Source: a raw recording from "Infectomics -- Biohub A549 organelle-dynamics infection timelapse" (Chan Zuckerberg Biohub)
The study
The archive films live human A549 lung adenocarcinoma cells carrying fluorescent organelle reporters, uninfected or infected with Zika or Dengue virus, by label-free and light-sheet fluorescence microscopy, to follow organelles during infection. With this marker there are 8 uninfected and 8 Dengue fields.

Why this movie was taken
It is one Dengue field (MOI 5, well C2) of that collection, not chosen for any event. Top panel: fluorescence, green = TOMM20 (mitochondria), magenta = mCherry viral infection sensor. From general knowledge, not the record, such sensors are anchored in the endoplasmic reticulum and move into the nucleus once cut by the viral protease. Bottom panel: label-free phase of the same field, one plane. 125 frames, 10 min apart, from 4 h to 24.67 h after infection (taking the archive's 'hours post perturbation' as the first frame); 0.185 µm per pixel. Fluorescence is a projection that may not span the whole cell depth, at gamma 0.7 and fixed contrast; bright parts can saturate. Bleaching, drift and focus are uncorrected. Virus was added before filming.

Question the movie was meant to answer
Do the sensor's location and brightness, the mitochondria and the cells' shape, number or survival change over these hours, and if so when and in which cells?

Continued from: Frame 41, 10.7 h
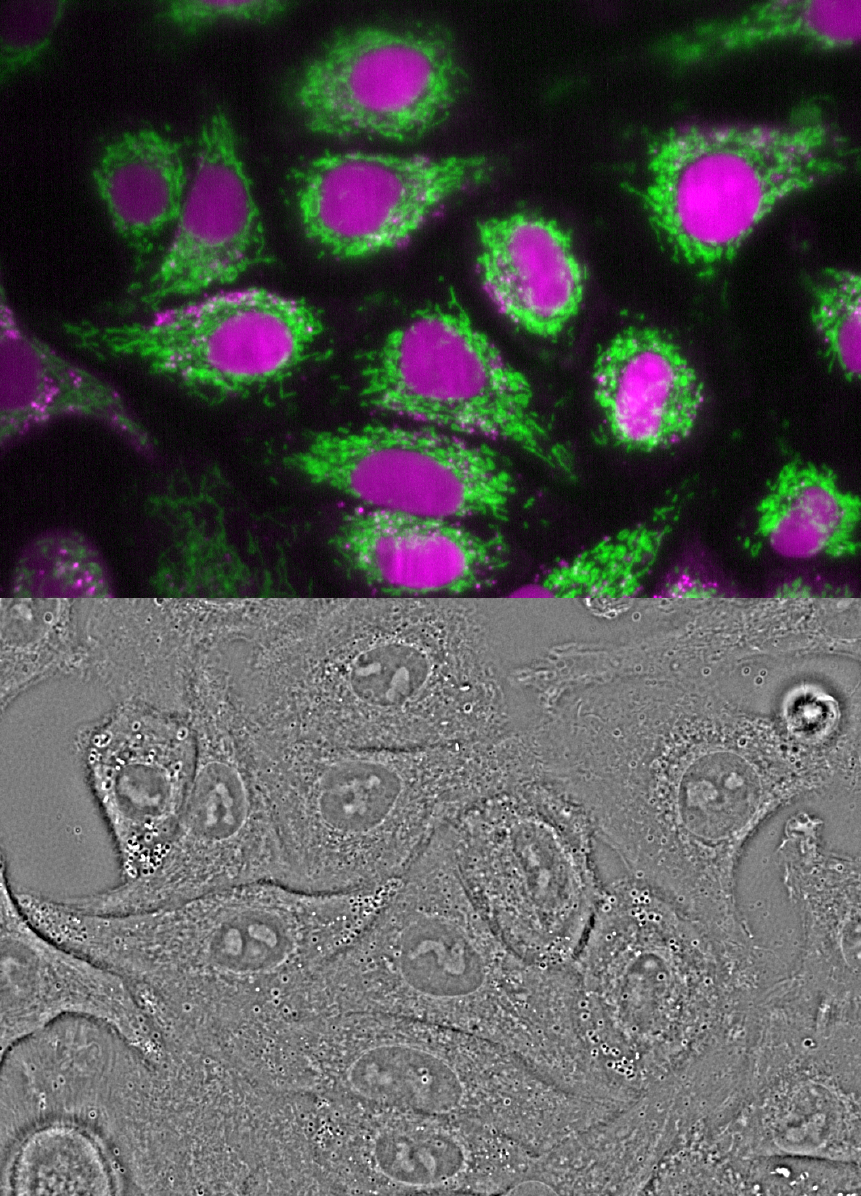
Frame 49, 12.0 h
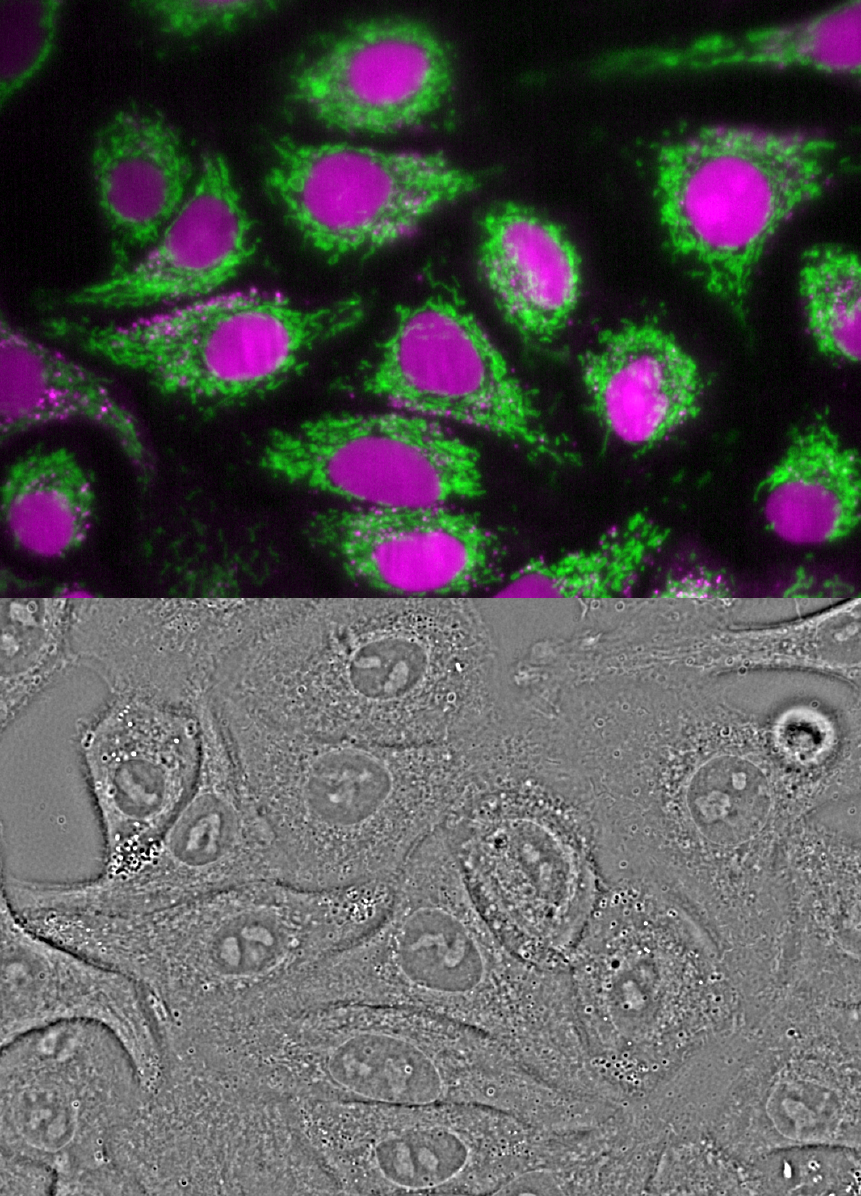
The lower-left cell completes mitosis, confirming the earlier reading of its rounding. At 10.8 h it is a smaller round body narrowing to a neck at the lower edge, probably cytokinesis; it is flattening with a small re-formed nucleus by 11.2 h, and has an evenly mCherry-filled nucleus by 11.5 h. By 12.0 h it is spread, with nucleoli and a compact mitochondrial network around the nucleus. Only one daughter is clearly visible; its sister probably lies beyond the lower edge. The nuclear recovery follows envelope re-formation, so it reports mainly reimport of mCherry that was already nuclear in the mother.

In the lower daughter of the right-edge division, mitochondria clear from over the nucleus and gather to one side, leaving a more even nuclear signal as interphase polarity returns. The left-hand daughter beside the compact cell pulls in its upper extension, carrying its nucleus and mitochondria down and sideways.

The sheet-wide nuclear gain slows, with most nuclei now about two to five times brighter than their own perinuclear sensor, so much of the reporter has probably been cut. The compact cell's nucleus stays dim, yet is about four times its faint cytoplasm: it expresses little reporter rather than lacking protease. Mitochondria remain largely tubular, and there is no new death by 12 h.

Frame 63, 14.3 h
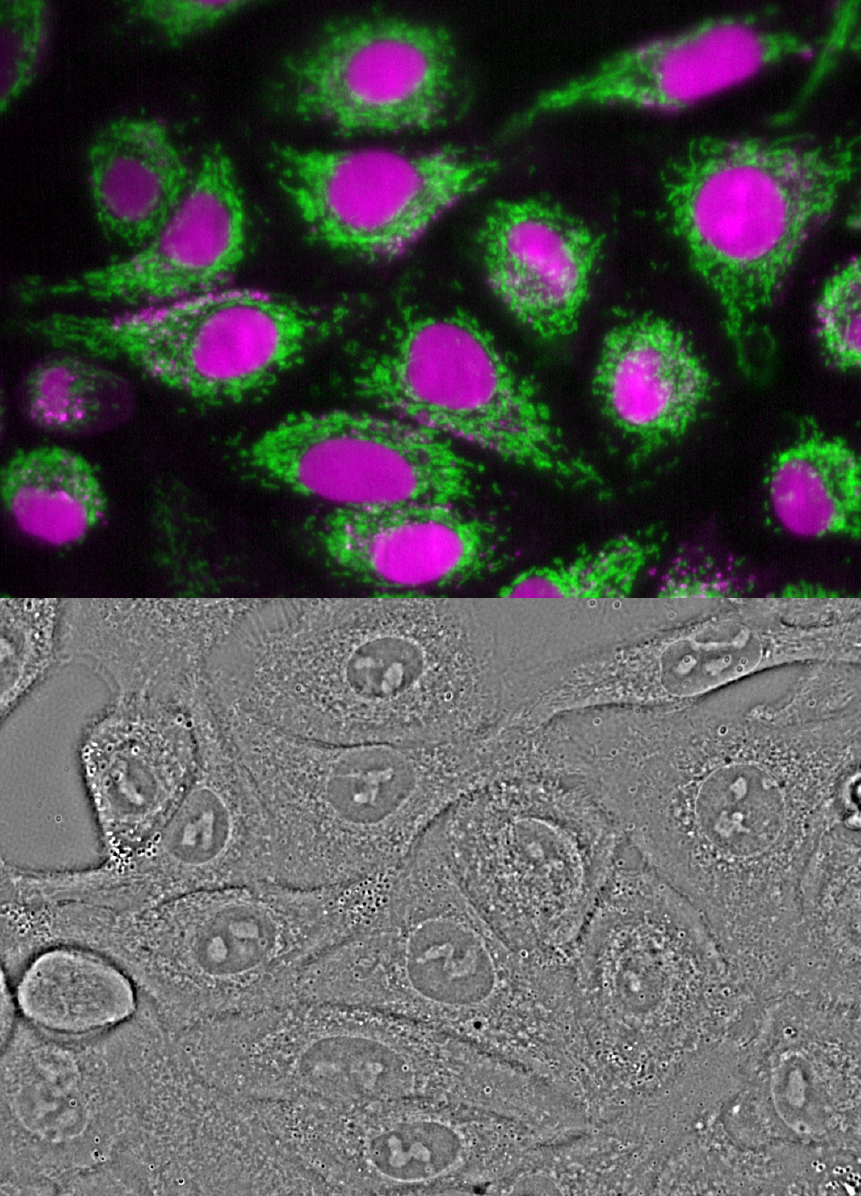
The cell at the left edge most likely divides, so mitosis continues to about 14 h after exposure. It stays spread with sensor puncta until about 13.7 h and is rounded up out of focus from 13.8 h. By 14.2-14.3 h a smooth oval body lies beside a second one cut off by the field edge, probably its sister. Smooth outlines without fragmentation favour daughters over a dying cell. In the visible one, mCherry is dotted with puncta but already gathering in a small nucleus, as in earlier daughters before reimport finished.

The spindle-shaped cell at upper right moves inward. Its nucleus travels nearly 30 µm from 12.0 h toward a tip that stays almost put, so its body is probably being pulled along an anchored extension. Its bright nucleus entered that way, so it gives no infection timing.

The round remnant drifts away from the upper-right cell, arguing against engulfment. That cell and the oval cell hold the brightest nuclei, both saturated, while the others gain only a little more, so the shift of sensor into nuclei is nearly complete. The upper-right cell's mitochondria reach into a lower extension. The oval cell flattens against its neighbours while mitochondria and puncta still overlap its nucleus. No death is evident.

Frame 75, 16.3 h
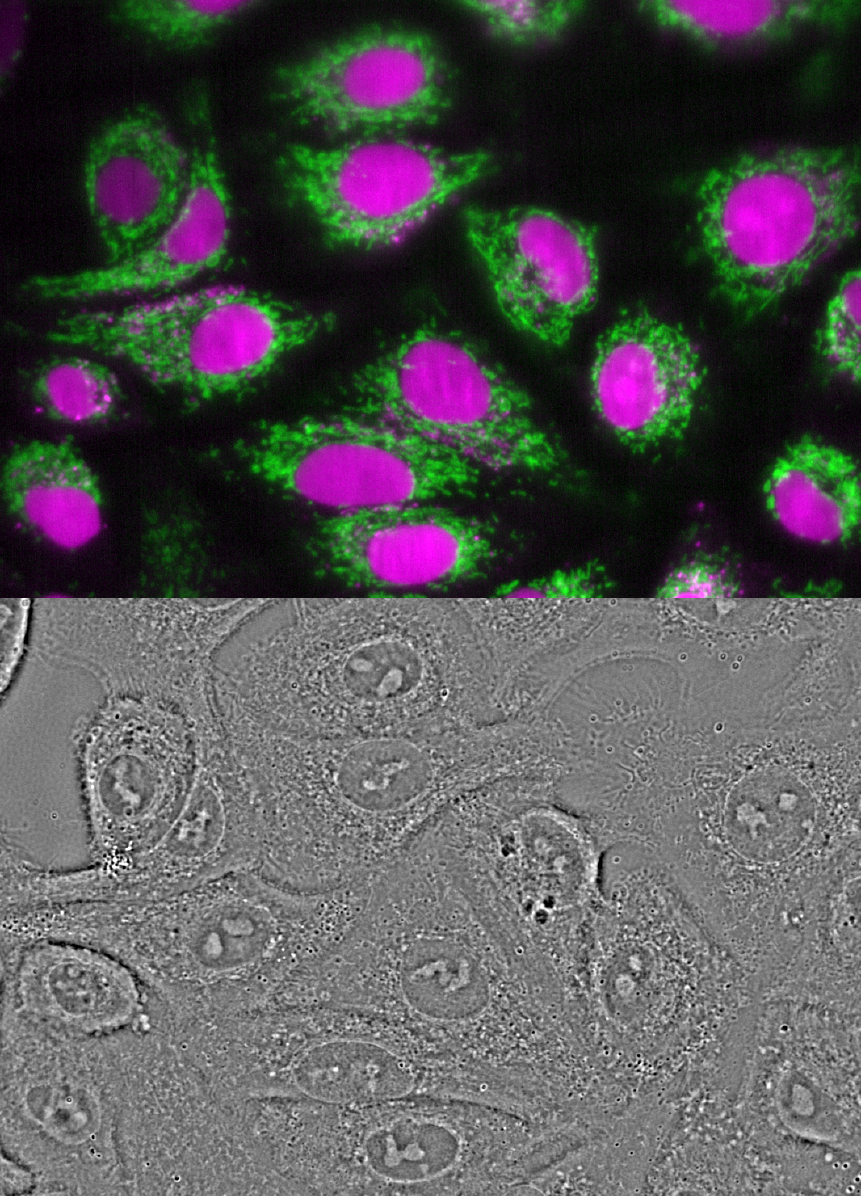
An oval cell in the centre-right of the sheet is developing vacuoles while it repolarises. Small inclusions collect beside its nucleus at about 15.3 h and enlarge by 15.7 h. They are dark in phase, whereas dense nucleoli are bright, so they are probably fluid-filled, such as swollen endosomes, macropinosomes or dilated ER. Zika can produce ER-derived vacuoles in other cells [PMC6971992], and this cell's sensor is already nuclear, but one uninfected cell in the experiment also carries large vacuoles, so vacuolation alone does not show viral injury. The cell's mitochondria clear from over the nucleus into long, curved threads, and by 16.0 h one margin has pulled in and thickened. Its intact nucleus and tubular mitochondria argue against death so far.

The rounded left-edge cell regains nucleoli and even nuclear mCherry, supporting division followed by reimport. It stays compact with a thick margin, however, and does not flatten as earlier daughters did within about an hour.

The compact left-hand cell flattens and loses many of its vacuoles, so its stress-like state was at least partly reversible. The spindle cell migrates mostly out of the field, and the upper-right cell withdraws mitochondria from its lower extension. Nuclear mCherry has levelled off in most cells, leaving few still to switch on.

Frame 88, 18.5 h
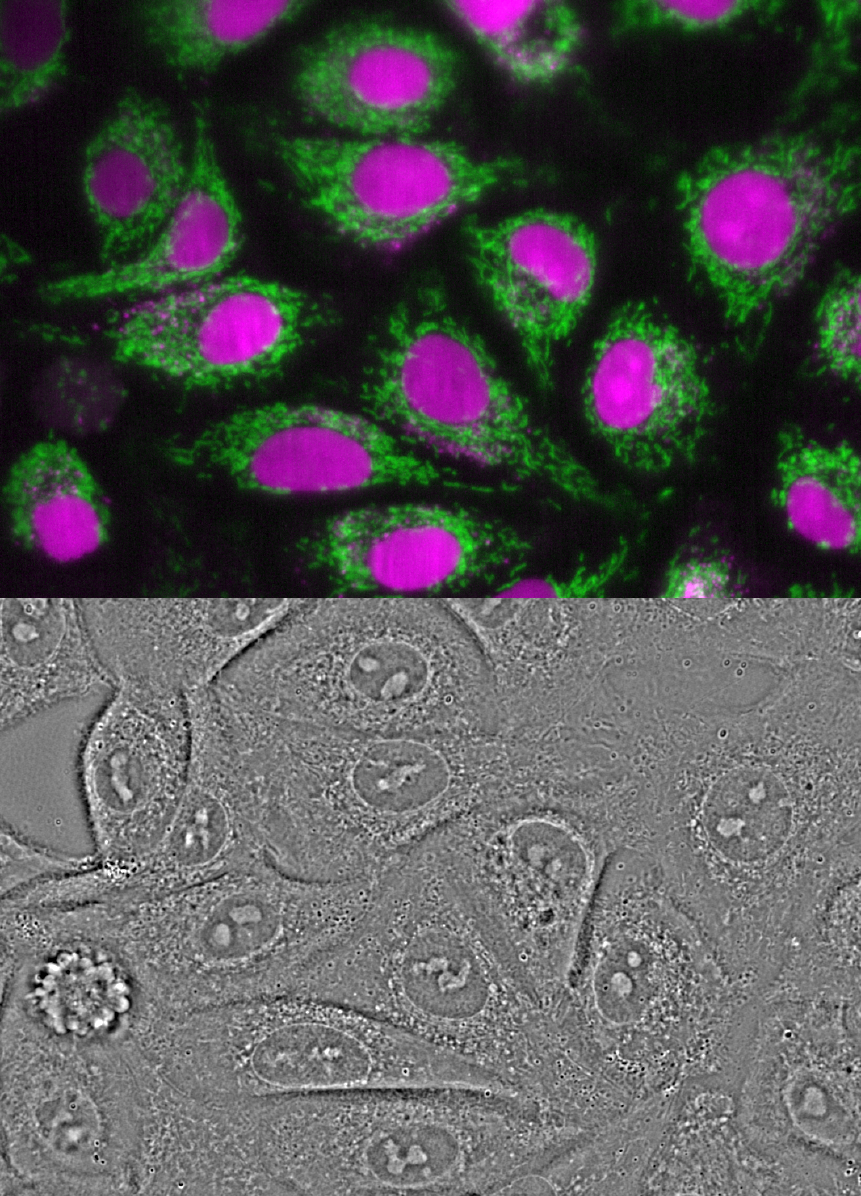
A small, compact cell at the left edge of the sheet dies, most likely by apoptosis, the first convincing death of a cell with an intact nucleus in this movie. It is the daughter born near 14.2 h, which never flattened. It stays contracted with a recognisable nucleus until 18.2 h; at 18.3 h it is a mass of blebs around a shrunken patch of mCherry, and by 18.5 h the patch is gone, leaving a faint haze over the whole body with scattered TOMM20 dots. That fits a condensing nucleus whose envelope then fails, and fragmented mitochondria, though lifting out of focus would also dim both. Mitotic rounding could disperse mCherry too, but such extensive blebbing favours death. The sensor had been nuclear in this cell since it was reborn from mitosis, about three times the perinuclear level, so it was probably infected; no further rise marked the moment of death.

The vacuolated cell instead recovers: its large vacuoles break up or shrink, and it extends a lower process filled with mitochondrial threads. Vacuolation was therefore not an immediate commitment to death.

A cell at the top edge shows a very bright nucleus with a large vacuole beside it, ringed by mitochondria. The elongated lower cell pulls in and thickens its lower margin. Surviving cells keep largely tubular mitochondria, and their nuclear mCherry stays high.

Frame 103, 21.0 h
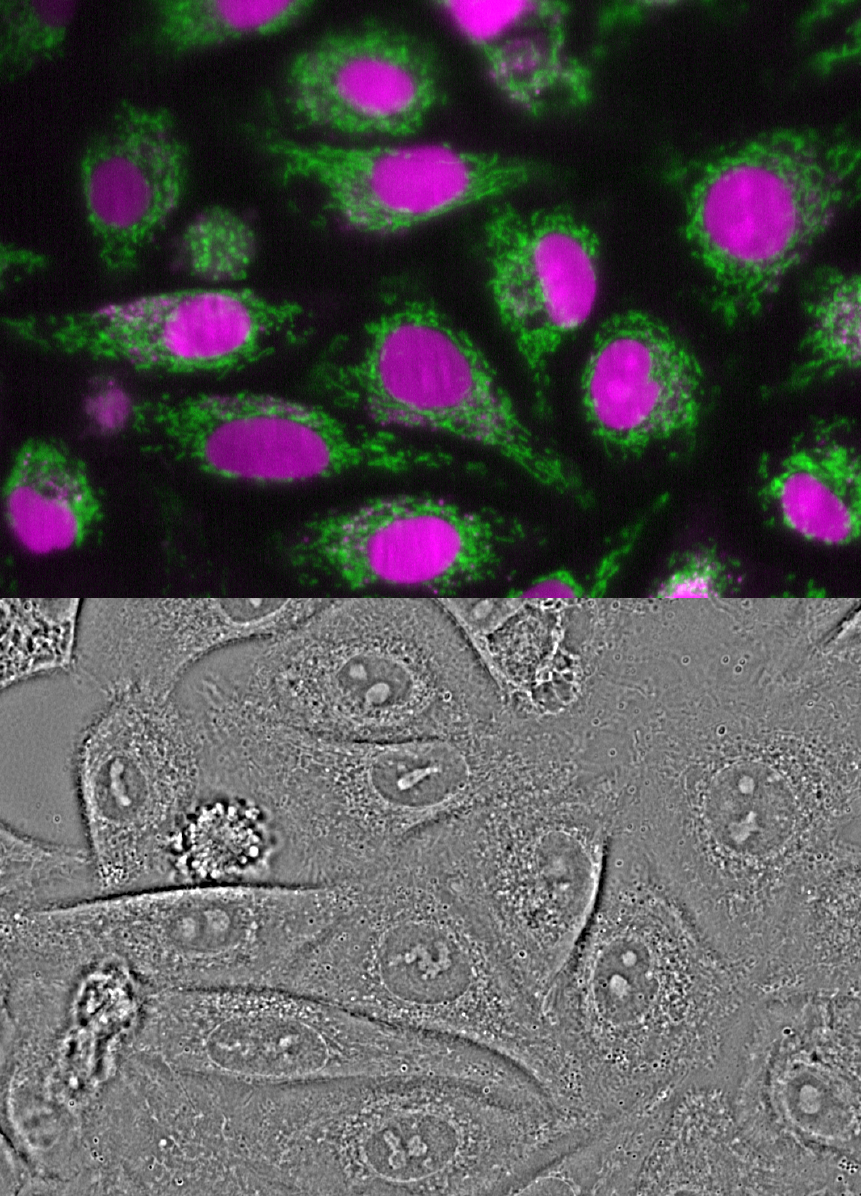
A second cell, the slender one beside the compact left-hand cell, probably enters apoptosis. It is still attached at 20.3 h, with an intact nucleus and threadlike mitochondria. By 20.5 h it has rounded into a crown of blebs, its TOMM20 is broken into dots and its nuclear mCherry has shrunk to a small patch. By 21.0 h that patch has faded too, which fits loss of nuclear integrity. Mitosis would also disperse mCherry, but most earlier divisions rounded more smoothly. Its sensor had been mainly nuclear for over ten hours, so it was probably infected, but its nucleus was only moderately bright and did not rise again before collapse; the sensor marks infection here, not the timing of death.

The first dead cell supports its earlier reading: it shrinks to an irregular remnant holding concentrated mCherry and never respreads. The cell between the two deaths extends leftward, carrying mitochondria into the new process, perhaps using freed space.

At the top edge, the cell with what is now the brightest nucleus in view develops a bubbly, vacuole-filled, contracted margin with clumped mitochondria, possibly early stress. A cell in the upper-left corner also fills with vacuoles although its nucleus is dim. The upper-right cell, first to shift its sensor, stays spread and intact.

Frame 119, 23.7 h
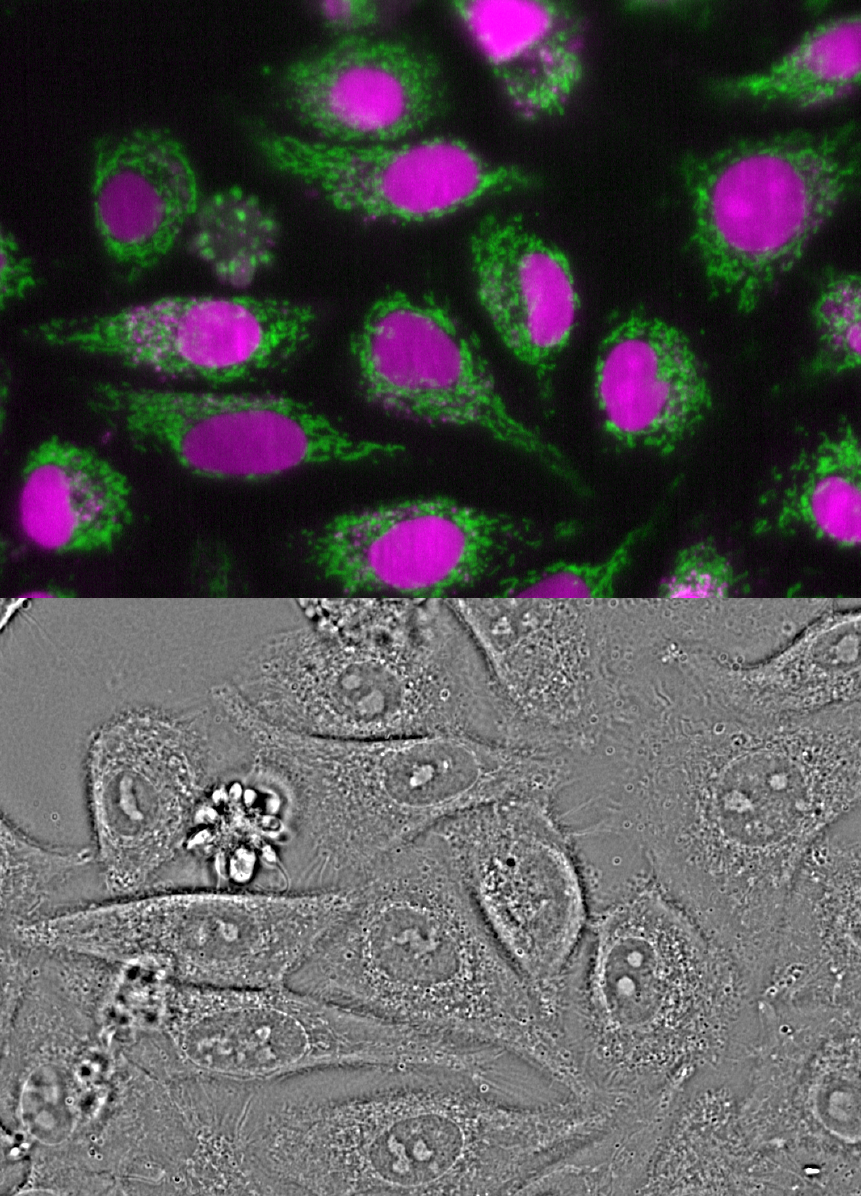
The second dying cell carries on through apoptosis-like disassembly, confirming its death: it never respreads, its blebs lengthen into a rosette of petals, and TOMM20 gathers into fewer, brighter dots within a weak haze. Its fragmented mitochondria are probably being carried into the protrusions. The first dead cell breaks into separate remnants and loses its mCherry by about 22.3 h, consistent with leakage or degradation.

The top-edge cell with the bubbly margin instead smooths and respreads by 23.2 h, with nucleoli visible, so its apparent stress was reversible, even with the brightest nucleus in view. The vacuole-filled corner cell retracts out of the field. Another top-edge cell suddenly withdraws from the sheet at 23.5 h, opening a gap, and rounds around a compact patch of mCherry; by 23.7 h a granular, contracted body sits there, and whether it is dying or dividing is unclear. The compact left-hand cell also loses its upper attachment and becomes more oval.

The formerly vacuolated cell pulls in its process and packs mitochondria beside a narrowed, indented nucleus, still with some vacuoles. Surviving cells remain largely tubular, and their sensor stays predominantly nuclear, with a slow decline in the central and lower cells that could be bleaching or falling reporter synthesis.

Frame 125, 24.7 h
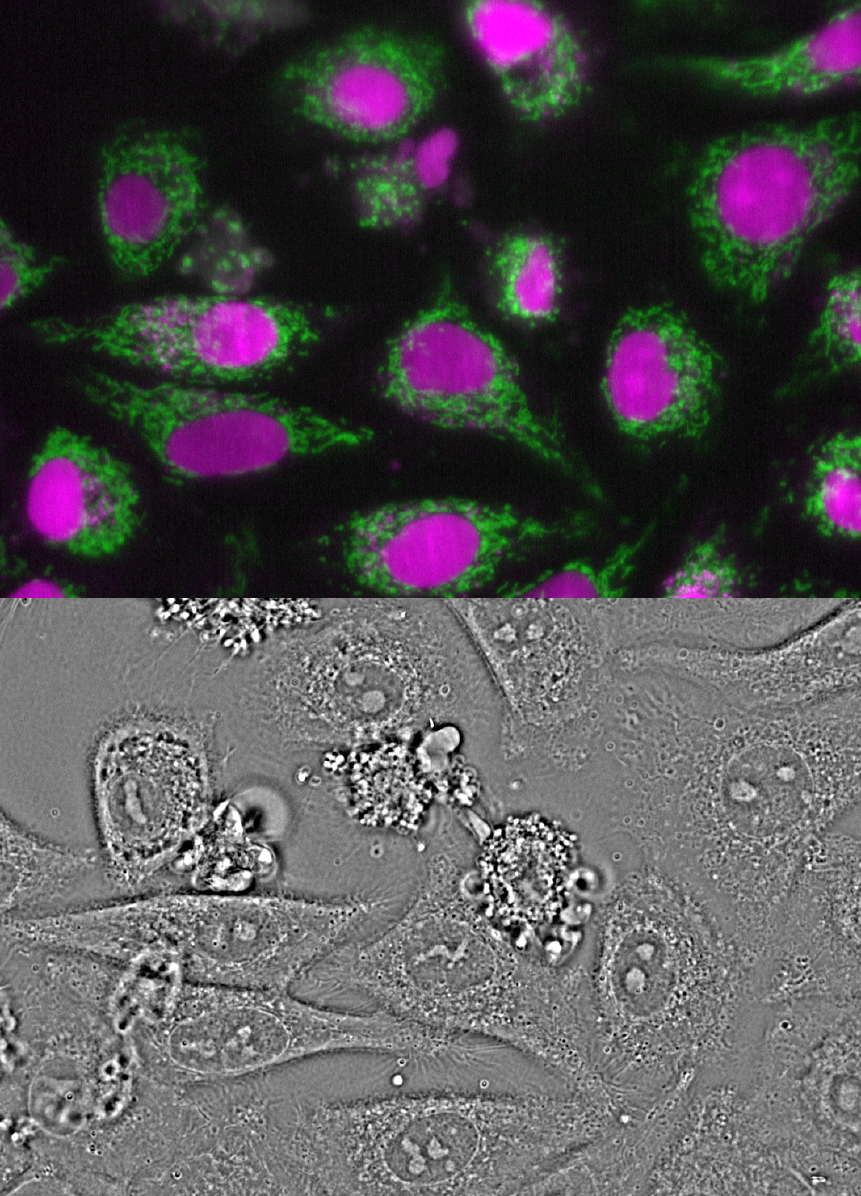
Death accelerates at the end: two adjacent cells collapse within about half an hour, probably by apoptosis. The elongated upper-central cell is spread with tubular mitochondria at 23.7 h, but by 23.8 h it is a blebbing ball with punctate TOMM20. By 24.2 h mCherry bulges from its edge in a smooth body that persists, either a condensed nucleus being extruded or reporter trapped in a bleb. Its formerly vacuolated neighbour narrows at 24.0 h and blebs by 24.2 h. Its shrunken nuclear mCherry remains, so chromatin is probably condensing before the envelope fails. That cell's recovery from vacuolation was therefore only temporary.

The granular top-edge body keeps only a TOMM20 haze and forms no daughters, favouring death. The compact left-hand cell thickens its margin but keeps its nucleus. The central cell extends mitochondria upward, perhaps into freed space.

Both dying cells had held predominantly nuclear sensor for half a day, and neither brightened further first, so infection preceded death by many hours. Most survivors remain tubular. Cells fragment in the same late hours in other dengue fields of this well, but none was seen to do so in three uninfected fields, which makes dengue injury the likely cause of these deaths, directly or through signals between cells.

